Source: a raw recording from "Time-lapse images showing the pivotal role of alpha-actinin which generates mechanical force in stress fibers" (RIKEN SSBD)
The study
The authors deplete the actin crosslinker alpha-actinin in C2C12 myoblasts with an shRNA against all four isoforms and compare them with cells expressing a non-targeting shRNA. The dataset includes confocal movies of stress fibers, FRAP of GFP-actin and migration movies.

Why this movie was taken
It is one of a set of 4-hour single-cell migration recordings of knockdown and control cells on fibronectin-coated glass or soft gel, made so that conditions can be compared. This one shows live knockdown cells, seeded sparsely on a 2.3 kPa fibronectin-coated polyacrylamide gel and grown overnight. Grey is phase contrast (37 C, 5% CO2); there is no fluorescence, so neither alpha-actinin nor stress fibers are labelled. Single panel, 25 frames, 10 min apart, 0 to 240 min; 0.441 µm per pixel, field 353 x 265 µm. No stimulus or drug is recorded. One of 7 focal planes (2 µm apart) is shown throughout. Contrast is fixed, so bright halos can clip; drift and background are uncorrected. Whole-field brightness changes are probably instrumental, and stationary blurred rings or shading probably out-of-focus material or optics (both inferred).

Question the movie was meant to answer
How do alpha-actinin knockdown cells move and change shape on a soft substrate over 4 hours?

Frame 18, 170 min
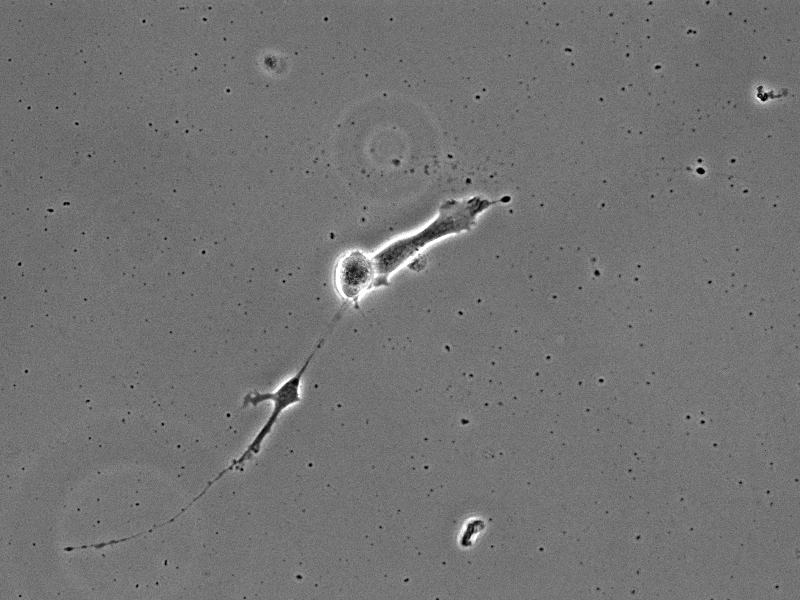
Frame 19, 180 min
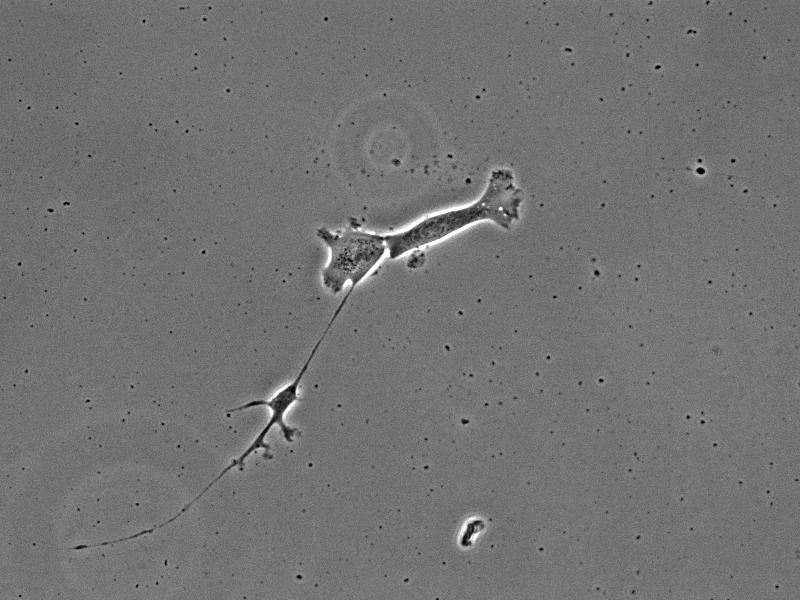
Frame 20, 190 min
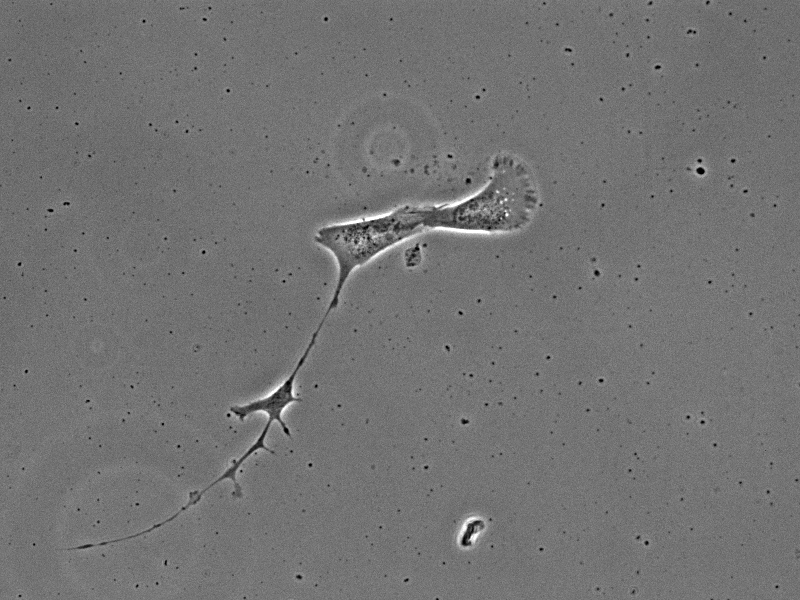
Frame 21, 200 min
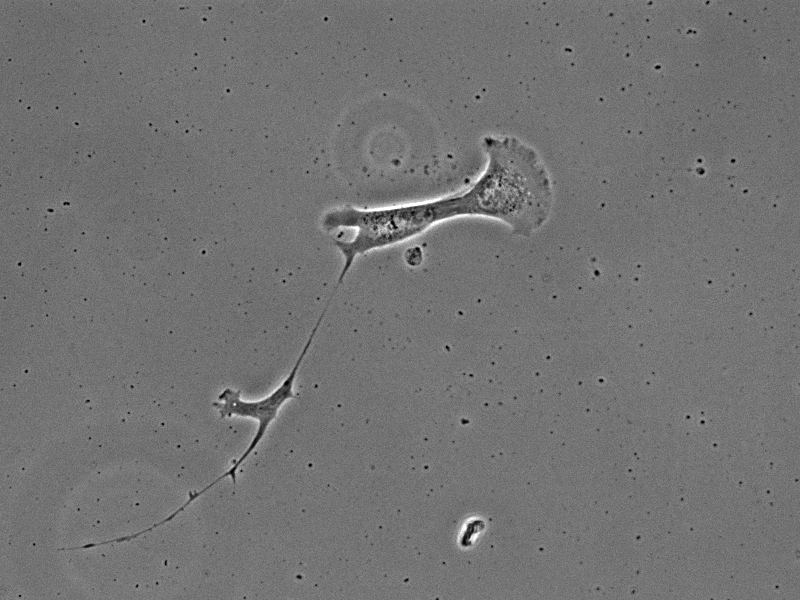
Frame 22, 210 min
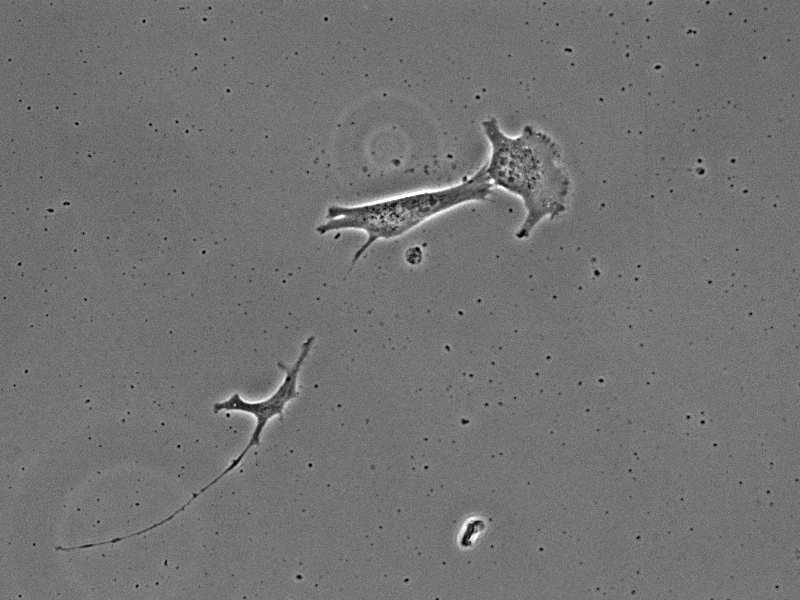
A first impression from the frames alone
Shed, apparently nucleus-free tail fragment keeps protruding and pulling. Seen: from 210 min a gap of about 30 µm separates the fragment from its cell. The fragment still thickens an arm, opens a ruffled tip (220 min), grows a fine process (230 min), remodels spurs and straightens a kinked arm (240 min). Known: some enucleated cells can polarise and move. Inference: local actin, myosin and adhesions can run an independent multipolar programme. The fragment repeats the mother's many-armed form while the nucleated daughters become broad-fronted. A fine tether to the cell could persist.

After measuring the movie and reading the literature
Tail piece left at division stays briefly active
In one of six movies, a piece of cell with no visible nucleus, left on a tail when a muscle precursor cell divided, kept pushing out and withdrawing arms for the last 30 minutes recorded, after its connecting thread was no longer visible.

What cannot be settled comes first. This is one fragment, watched for 30 minutes after separation, without membrane, DNA, actin or force markers. Complete severance, absence of DNA, mechanism and any role of alpha-actinin loss are untested.

When this knockdown myoblast divided, a branched node on its long tail stayed on the soft gel while the body rounded and split. The node lost its arms as the cell rounded, was a smooth spindle at cytokinesis (160 min), and had a ruffled arm again at 170 min while still joined to the lower daughter. The daughter moved away, the thread thinned, and between 200 and 210 min it vanished, leaving a visible gap of about 28 um. A line search that clearly finds the thread at 200 min finds nothing above background at 210, 220 and 230 min. At 240 min it finds a marginal continuation of the fragment's new process. A finer or out-of-plane tether remains possible.

The fragment then changes shape actively. Its freed arm becomes blunt, opens a two-lobed ruffle, then extends 14-19 um in 10 min, depending on threshold, towards the departed cell. Recoil would go the other way. The left arm withdraws and a lower spur becomes a ruffled lobe. My area-turnover measure does not add independent proof: the thin arc of the same tail scores similarly, because thin structures segment poorly. The evidence is the ruffles and the new process, visible directly. Between 230 and 240 min the tip did not advance further.

Projection or averaging did not create this: each frame is one focal plane, the plane is constant, and drift is below 0.05 px. But one plane of seven could hide a raised tether, and 10-minute sampling hides the moment of parting and could merge several protrusion cycles.

The reader's 'pulling' and 'independent multipolar programme' go beyond the data. A kinked arm straightens, which tension of several kinds could do, and the arms sit on the mother's old branch point. Of four tail remnants seen in six movies, only this one makes sheets and processes; the others bead, bud knobs or bleb. No control remnant could be scored. The tail in _14 blebbed instead of regrowing, which also weakens the idea of a mitotic on-off switch acting through the thread.

Motility without a nucleus is established for enucleated fibroblasts (PMC7500557) and natural anuclear neutrophils (PMC13419584). What is left as new is a single natural, post-mitotic example in a myoblast. The source paper could not be read.

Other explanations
1. Persisting unseen tether, about 15%: nothing at f22-24, but the floor is about -2 to -3 grey levels, only one focal plane is shown, and f25 is marginal. 
2. Passive recoil and straightening as the full explanation, about 5%: predicts retraction only, but the arm advances 14-19 um in 10 min and new ruffles form. It may explain the first recoil and part of the f25 straightening. Refilling of an unseen residual membrane thread by cytoplasm, near the old line, could account for part of the advance; not excluded, though no track is seen at f22-23 and it would not explain the ruffles. 
3. Dying remnant, about 3%: beading or blebbing occurs in _9 and _14, but sheets and tapered processes form here; late fate is unknown as the movie ends. 
4. Separate nucleated cell, about 1%: continuous tracking from the mother's tail. Micronucleus or DNA inside: about 5%, not excluded. 
5. Drift, focus or mask artefact creating the shapes, <1%; mask noise does affect the turnover numbers. 
Percentages are judgements and not exclusive.

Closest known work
Nearest opened: PMC7500557, enucleated fibroblasts keep mechanical properties; it cites Goldman 1973 and Graham 2018 for normal behaviour, polarity and 1D/2D migration without a nucleus. Same: nucleus dispensable for motile activity. Differs: whole cytoplasts made by enucleation, not a tail piece left at division. 
PMC13419584 (opened; preprint): naturally formed anuclear neutrophils, plastic and motile in lung capillaries. Same: natural and active. Differs: whole cell loses its nucleus; not a tail remnant. 
PMC2978680 (opened): ACTN4-deficient fibroblasts have twice the protrusions and no main lamellipod. Same: many-armed. Differs: nucleated, no fragments. 
Abstracts only: PMC5206284 (lamellipodial fragments, model), PMC12341899 and PMC6841717 (enucleated amoebae), PMC11473597 (migrasomes on retraction fibres). 
From memory only, untested: Albrecht-Buehler 1980 fragments, keratocyte fragments, glioma cytoplasts. 
Left as new: one natural, post-mitotic example in a C2C12 myoblast on soft gel; novelty of even this is limited by a search that could not reach the older literature.

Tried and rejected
IoU turnover as stand-alone proof: rejected, the distal arc overlaps the fragment's range. Residual track along the old thread at f22-23: none above noise. Skeleton endpoint counts: inflated by dots and background patches. Upper tip at f20-21 (y 331): cut edge of the mask, not a measurement. Net crawling: mask centroid moves about 11 px across and 10 px down from f22 to f25 (about 7 um) as arms change, with the arc anchored, so not claimed. This corrects the 11-12 um in my first version. Knockdown versus control: control remnant off frame. Guessed PMC id unavailable.

